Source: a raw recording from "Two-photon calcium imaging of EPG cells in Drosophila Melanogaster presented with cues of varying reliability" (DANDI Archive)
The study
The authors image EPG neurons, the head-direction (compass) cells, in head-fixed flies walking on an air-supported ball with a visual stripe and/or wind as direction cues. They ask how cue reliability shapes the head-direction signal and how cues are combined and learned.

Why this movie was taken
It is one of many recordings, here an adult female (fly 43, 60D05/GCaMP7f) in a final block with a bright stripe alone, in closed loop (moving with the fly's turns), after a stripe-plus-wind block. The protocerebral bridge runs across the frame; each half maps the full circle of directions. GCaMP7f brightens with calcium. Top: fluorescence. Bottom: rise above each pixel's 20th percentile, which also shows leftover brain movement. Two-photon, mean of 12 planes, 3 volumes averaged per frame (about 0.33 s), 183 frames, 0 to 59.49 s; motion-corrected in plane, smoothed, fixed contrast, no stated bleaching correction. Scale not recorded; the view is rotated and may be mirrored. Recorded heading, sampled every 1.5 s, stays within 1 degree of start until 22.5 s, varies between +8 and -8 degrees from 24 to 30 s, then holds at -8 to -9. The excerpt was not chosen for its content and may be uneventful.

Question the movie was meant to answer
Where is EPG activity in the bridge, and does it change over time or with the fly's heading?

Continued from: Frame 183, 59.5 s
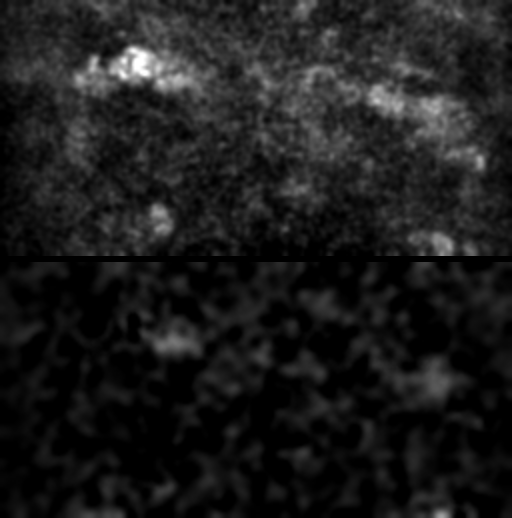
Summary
EPG neurons encode heading as one calcium bump on the ellipsoid body ring, copied into both bridge halves. In other work, recurrent excitation and inhibition (partly through Delta7) sustain it, PEN neurons shift it during turns, and ring neurons anchor it to cues.

Here a standing pair of bumps is probably present throughout: the peak glomeruli stay about two to three times brighter than their bump-free level in this fly's other recording. Baseline subtraction hides most of it. From 0 to about 22 s, with heading within 1 degree, the bumps jittered around one position, mostly within 10-15 degrees, and held most steadily from 17 to 22.6 s. They surged by 23.9 s, near the first recorded heading change, and until about 30 s swung back and forth by 17-28 degrees of compass angle, about half a glomerulus, often within 0.33 s (25.2, 28.1, 28.8 s), once sliding over about 0.9 s (to 29.7 s). One position held from 25.2 to 27.8 s, another from 30.4 s. The extra activity ebbed gradually to about 35 s; the dip at 31.7 s was brief. Afterwards the bumps stood near their original position, apart from brief shifts such as 37.9 and 50.3-51.3 s. PEN input, arousal and stripe anchoring are my inferences; none was measured.

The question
Largely answered for position. EPG activity sits in a group of neighbouring glomeruli in each half, spaced as copies of one ring bump, and it stays near one place for the whole minute, as expected for a heading that spans only about 17 degrees. At 27.8 s it leans lateral in the brighter half and medial opposite; by 30.4 s it leans to the core and just inside it, with a lateral patch opposite.

Whether it follows heading is only suggested. Two of the three largest recorded heading changes (to 25.5 s and to 28.5 s) came with shifts in the direction this fly's other recording predicts, but larger than the turns; the third (to 27 s) came with none. Heading was sampled every 1.5 s, so brief turns could be missed. Bump strength rose in the turning period (23.9 versus 45.4 s). Focus shifts, notably at 27.8 and 31.7 s, limit amplitude readings.

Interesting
1. Bump strength rose before or around the first recorded turn and ebbed over about 5 s after turning ended. Arousal or movement drive may set the gain of the ring. Moderately sure of the timing, unsure of the cause, from one episode. Test: align amplitude to full-rate ball velocity across many bouts, with a calcium-independent red marker to correct for focus.

2. A persistent bump in a fly that barely turns can be mistaken for resting brightness, because a percentile baseline removes it. Fairly sure, from the comparison with one recording of the same fly, though depth or gain may differ. Test: rotate the stripe in open loop to move the bump away, and use that floor as the baseline.

3. The bump swung farther than recorded heading while strong, and jittered by about 6 degrees (standard deviation) while heading was steady. This could be brief unsampled turns, overshoot, or noise in a weakly anchored ring; discrete favoured positions are not needed, since intermediate angles occur. Unsure of the cause. Test: faster imaging with full-rate heading, with the stripe on and in darkness.

